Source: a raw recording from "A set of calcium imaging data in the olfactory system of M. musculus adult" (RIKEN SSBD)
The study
Two-photon GCaMP imaging in living adult mice of sensory neurons, their axon terminals in olfactory bulb glomeruli, and mitral/tufted cells. The collection compares activity during nasal airflow (natural breathing, artificial sniffing or continuous flow) and during odors at several dilutions.

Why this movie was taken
It is one odor trial of many, in a tracheotomized mouse. GCaMP3 (brighter when calcium rises) reports mitral/tufted cells, inferred to be dendrites in glomeruli. Odor: acetophenone 1:100 (inferred from the label) for 12 s, with artificial sniffing at one cycle per 0.6 s (inferred). Stimulus times are not recorded; onset near 55 s is an estimate from other sampled trials. Both panels show the same 330 x 24 µm strip, 0.66 µm per displayed pixel. Top: gray fluorescence, fixed contrast. Bottom: blurred dF/F against the 48-53 s mean; black no change, red +30%, yellow +80%, white +150% or more, blue -25%, cyan -50%. The 296 frames, 0.095 s apart (each the mean of 3 scans), cover 48.0-75.9 s of an 81 s recording. No motion or bleaching correction; detector offset not subtracted.

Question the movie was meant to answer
Does fluorescence in this strip change around the odor exposure, and if so where, when and in which direction, and does it follow the sniff cycle?

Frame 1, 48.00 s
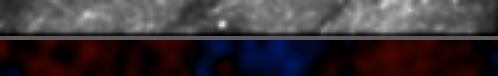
The mitral and tufted cells are in their pre-odor state, with calcium in their dendrites varying only modestly from one patch of neuropil to the next. GCaMP3 fills a fine, mottled meshwork divided by two darker oblique gaps into three territories of roughly 70-100 µm, the size of mouse glomeruli. These are probably neighbouring glomeruli filled with dendritic tufts; the gaps may be vessels or periglomerular cell layers, and the compact bright spot in the first gap could be a dendrite in cross-section or a small soma.

In the mouse bulb generally, each glomerulus collects axons from sensory neurons expressing one odorant receptor. Their glutamate excites mitral and tufted dendrites, directly and through external tufted cells, while periglomerular and short-axon cells provide inhibition. Calcium entering through NMDA receptors and voltage-gated channels brightens the sensor. Because airflow alone can drive sensory neurons, sniffing may already pattern this baseline; acetophenone will test which glomeruli are excited, suppressed or indifferent.

Here the two outer territories sit slightly above their 48-53 s mean and the middle one slightly below. That contrast suggests the territories fluctuate separately, perhaps at different sniff phases, but one frame cannot separate this from slow drift or small tissue movement.

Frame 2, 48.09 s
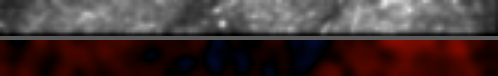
The mitral/tufted dendrites brighten slightly and together within 95 ms, in all three territories. GCaMP3 beyond the second gap climbs from about 5% to 10% above its 48-53 s mean, with patches near 15%, while the middle territory gains about as much, from roughly 6% below its mean back to it; the first gains least. The shared direction suggests a common input, to which the middle territory may respond later rather than less.

One candidate is an artificial sniff: airflow can drive sensory neurons mechanically, and the resulting glutamate release would let calcium into the tufts. GCaMP3 can begin to rise this quickly. In a tracheotomized mouse, breathing and heartbeat can move the brain independently of nasal airflow, but the compact bright spot neither shifts appreciably nor brightens here, as a sizeable focus change might make it do. A rise recurring every 0.6 s would favour sniffing; this single step is not yet an established event.

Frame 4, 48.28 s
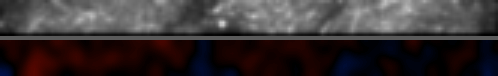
The mitral/tufted dendrites beyond the second gap lose their brief rise while those in the middle territory pass their own crest, so the two peak about one frame apart. GCaMP3 beyond the gap falls from roughly 10% above its 48-53 s mean to about that mean within 0.19 s; the middle territory goes from its mean to about 5% above at 48.19 s and is still about 3% above it, and the first stays slightly above.

This offset fits one input reaching the glomeruli with different delays. The fall is fast but not too fast for the sensor: in beating heart cells GCaMP3 signals decay in roughly 0.22-0.25 s (PMC4630588), and returning to the mean need not mean that calcium has been fully cleared. Photon noise and small focal movement matter at this amplitude. Less than one 0.6 s cycle has passed, so the rhythm cannot yet be tested.

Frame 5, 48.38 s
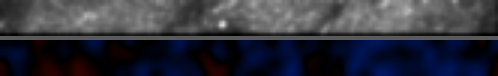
The mitral/tufted dendrites dim slightly across all three territories within 95 ms, so the middle territory now follows the one beyond the second gap downward. GCaMP3 falls to about 5% below its 48-53 s mean beyond the gap and about 4% below in the middle, while the first returns to its mean with small patches above it. The divergence at 48.28 s therefore looks like a short delay between territories, though one cycle cannot exclude noise.

The decline could be calcium returning toward a trough after a sniff-driven rise near 48.09 s, as glutamate release wanes and pumps clear calcium. Active suppression by periglomerular inhibition is possible but not needed to explain so small a drop. The compact bright spot stays in place and bright, which argues against a sideways shift or a general loss of excitation light. If sniffing sets the rhythm, the dendrites should brighten again near 48.7 s. The estimated odor onset is still more than 6 s away, so this is baseline variation.

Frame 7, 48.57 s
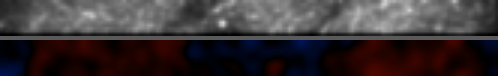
The mitral/tufted dendrites of the two outer territories brighten together, while those in the middle lag. GCaMP3 stays at or slightly below its 48-53 s mean until 48.47 s. Within the next 95 ms it rises to about 4-5% above it in the outer territories, the largest step being beyond the second gap, while the middle one is still about 2% below.

Nearly the same contrast was present at 48.00 s, about one sniff earlier. This first repeat modestly supports airflow-driven glutamate release, with the middle glomerulus responding later. The rise largely respects the territory borders and spares the compact spot, so a uniform change in excitation light is unlikely. Focal movement remains possible, because fine dendrites sharpen as they brighten. If the cycle is real, the middle territory should rise next, near 48.7 s.

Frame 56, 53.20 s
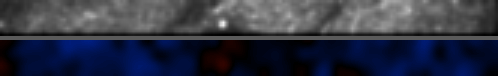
The mitral/tufted dendrites have kept up a regular rhythm with no lasting rise: GCaMP3 beyond the second gap dips every 0.60 s, eight cycles between the lows at 48.38 and 53.20 s. The ripple is strongest there, about 6-7% either side of the 48-53 s mean, slightly smaller in the middle, and weakest in the first territory; the middle trails by just under 0.1 s. In the latest cycle the territory beyond the gap rises from 52.82 s to about 7% at 52.92 s, the middle follows weakly at 53.01-53.11 s, and most of the strip is low again at 53.20 s.

This matches the inferred sniff period, so airflow probably drives these glomeruli with different strength and delay. Calcium imaging elsewhere finds many tufted cells, and fewer mitral cells, locked to sniffing without added odor (PMC7378796). A tracheotomized mouse's own breathing need not share this period, and the compact spot ripples much less than the dendrites beyond the gap, so movement through focus is a weaker explanation, though ventilation set to the same rate would remain possible. The first territory, though its mean is now a few percent low, has drifted up as well as down, which points away from steady bleaching.

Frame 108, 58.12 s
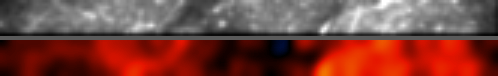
The mitral/tufted dendrites have switched into a sustained, high-calcium state, consistent with an acetophenone response that began between 55.09 and 55.28 s. The first affected cycle raises all three territories alike: by 55.38-55.47 s GCaMP3 stands about 20% above its 48-53 s mean beyond the second gap, 23% in the middle and 31% in the first. The next two cycles add more, and the first territory reaches about 53% at 56.70 s and the one beyond the gap 55% at 57.08 s. The middle peaks at only 28% near 55.94 s and has shrunk to 17% crests and 3-5% troughs by 57.7-58.1 s. The outer territories are past their peaks too; the first has fallen to about 18%.

Odor-driven glutamate release probably recurs with each sniff, so calcium builds up in steps and does not return to baseline between them. The dark gaps also brighten by about 20%, so out-of-focus light from responding neuropil may supply part of the weak middle signal; its glomerulus may bind acetophenone poorly or be strongly inhibited. The compact spot rises by only about 10-15%, and the response edge follows the second gap, so brighter excitation or a focus shift alone is unlikely.

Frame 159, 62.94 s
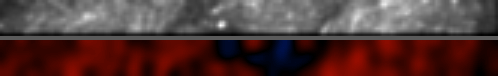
The mitral/tufted dendrites of both outer territories still respond about 8 s after onset, but at roughly half strength. Beyond the second gap, the fall comes as a step: GCaMP3 crests drop from about 42% above the 48-53 s mean at 58.31 s to 26% at 58.88 s, then hold near 24-30% for seven sniffs, with troughs of only 3-10% from 59.25 s. The first territory declines less evenly, rebounding to 34% at 59.63 s, and its latest crest, 23% at 62.56 s, follows the one beyond the gap by about 95 ms.

The odor is presumably still present, so the loss suggests adaptation, by receptor desensitization, weaker glutamate release or growing inhibition; bleaching would not make such a step. In other mice, habituation after a 30 s odor was traced mainly to the sensory neurons (PMC4585128). Calcium now almost returns to baseline between sniffs, so the tonic part of the response has faded more than the sniff-locked part. The staggered peaks favor sniff-driven input with different delays over one shared focus shift. The middle territory is down to crests of about 10% and troughs just below its mean, which could be weak suppression or drift.

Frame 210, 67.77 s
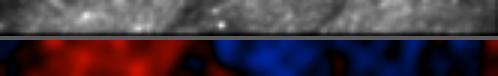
The mitral/tufted dendrites of the two outer territories part just as the odor should end: those beyond the second gap lose what remained of their response, while those of the first flare up. Beyond the gap, GCaMP3 crests shrink from 23% above the 48-53 s mean at 63.13 s to 11-16% by 64.2-66.1 s, reach 18% once more at 66.73 s, then drop to 8% at 67.29 s and slightly below the mean by 67.58 s. The first territory, down to crests of 10-14% by 66.2 s, climbs to 25% at 67.48 s, with patches near 30%, and is still about 15% above its mean.

Opposite changes in neighbours argue against bleaching or focus as the sole cause. The last drop beyond the gap fits odor removal near 67 s, coming on top of earlier adaptation. The first territory's late rise could be release from inhibition, slower clearance of odor from its receptors, or an off-response.

The middle territory's mean has been slipping below baseline since about 65 s and is now 10% below. Lateral inhibition or reduced excitatory drive could lower its calcium; slow focal drift could contribute.

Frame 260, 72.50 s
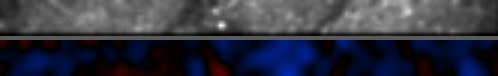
The mitral/tufted dendrites of the first territory have now lost their sustained response, and the strip is back to a small ripple like the one before odor. GCaMP3 there falls from about 15% above its 48-53 s mean at 67.77 s to about 1% by 68.33 s, as expected when glutamate release stops and calcium is cleared. A smaller rise to 12% returns briefly at 71.0-71.1 s, so the territory also fluctuates over seconds.

The other two territories undershoot. Beyond the second gap, troughs reach about 10% below the mean at 68.8-68.9 s before the average returns to baseline by about 70 s; the middle averages about 8% below near 69 s and is still 5-6% below in the last cycles. A shared dip after odor favors reduced synaptic drive or lingering inhibition, and in other mice suppressed mitral/tufted responses usually accompanied lower glutamate input (PMC8059884). Focal drift could add to the middle territory's slower recovery.

In the latest cycle the dendrites beyond the gap crest at about 7% at 72.12 s and the middle one again lags, reaching its mean at 72.21 s. The ripple keeps its 0.60 s period, so airflow alone probably drives it, if sniffing continues.

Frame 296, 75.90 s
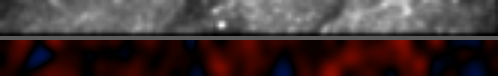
The mitral/tufted dendrites have settled back into their pre-odor ripple about 9 s after the estimated odor end, with no sustained response left. From a trough at 75.43 s, GCaMP3 beyond the second gap rises first, reaching about 13% above its 48-53 s mean at 75.71 s. The middle territory is still below its mean at 75.52 s, peaks near 12% at 75.81 s, and both are falling by 75.90 s. This order, and the 0.60 s period throughout, match the cycles before odor, so airflow alone probably drives these glomeruli with different delays.

The middle territory has recovered sniff by sniff, its average moving from about 5% below its mean to just above it, which makes bleaching an unlikely cause of its dip and favors waning inhibition or returning synaptic drive; slow focal drift remains possible. The first territory reaches only about 6% in this last cycle, but it swelled to 18% at 74.01 s, so slower, irregular activity rides on its weak ripple. Its strong odor response beside this weak ripple suggests that acetophenone sensitivity and airflow sensitivity differ between glomeruli, probably reflecting different receptor inputs and local inhibition.

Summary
Sensory axons carrying one receptor type converge on each glomerulus and release glutamate onto mitral/tufted dendrites, while local interneurons inhibit them; GCaMP3 reports the resulting dendritic calcium. Before odor, three probable glomeruli rippled every 0.60 s, most strongly beyond the second gap, with the middle one trailing by just under 0.1 s. The odor response began at 55.1-55.3 s in all three within one sniff, at similar strength (about 20-31%), then built up over the next sniffs to about 53% in the first territory (56.70 s) and 55% beyond the gap (57.08 s). The middle peaked at 28% near 55.9 s, part of which may be out-of-focus light, and faded fast. Beyond the gap the response halved near 58.5 s, weakened again near 64 s, and what remained vanished at about 67 s, when the odor should end: adaptation first, then odor removal. The first territory flared to 25% at 67.48 s before falling to baseline by 68.33 s. The middle territory, and briefly the one beyond the gap, then sat below baseline. By 75.90 s only the ripple remained, probably airflow-driven.

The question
Largely answered. Fluorescence rises in all three territories from 55.1-55.3 s, strongly and for about 12 s in the outer two, weakly and more briefly in the middle. It ends differently: beyond the gap it drops below baseline at about 67.6 s, while the first territory is still 15% above at 67.77 s. The middle averages 7-8% below baseline at 67-69 s and recovers by 75.90 s. Before, during and after odor, all three follow a 0.60 s rhythm that matches the inferred sniff period. Three other trials of the same field show the same period at different starting phases, and the same order of territories at baseline. The ripple is poorly related to sideways shift and much weaker in the compact spot than in the dendrites beyond the gap, so movement is unlikely to explain it. Without a sniff or valve record, sniff locking is well supported but not proven, and exact odor latency cannot be measured.

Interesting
1. The outer territories share acetophenone sensitivity but end differently. In the three other trials too, activity beyond the gap drops at about 67-68.4 s while the first territory outlasts it. Lingering odor at its receptors, release from inhibition or an off-response could explain this; I am confident of the difference, not the cause. Imaging axon terminals alongside dendrites, with GABA receptors blocked, would separate these.

2. Odor changes timing as well as strength. Relative to the territory beyond the gap, the middle moves from about 0.09 s late to 0.03 s, while the first moves from about 0.05 to 0.12 s; the other trials show the same directions. Odor-driven input may therefore reach each glomerulus with a different delay from airflow-driven input; confidence is moderate, because these lags are near one frame. Faster imaging with a recorded sniff would test it. Stopping nasal flow with ventilation unchanged would show whether airflow is needed.

3. After odor, the middle territory and the one beyond the gap undershoot, in the other trials as well. This may be inhibition or reduced glutamate drive; in other mice suppressed mitral/tufted responses usually accompanied lower glutamate input (PMC8059884). Confidence in the dip is moderate, in its cause low. Glutamate imaging, a calcium-insensitive reference dye and local GABA blockade would help.

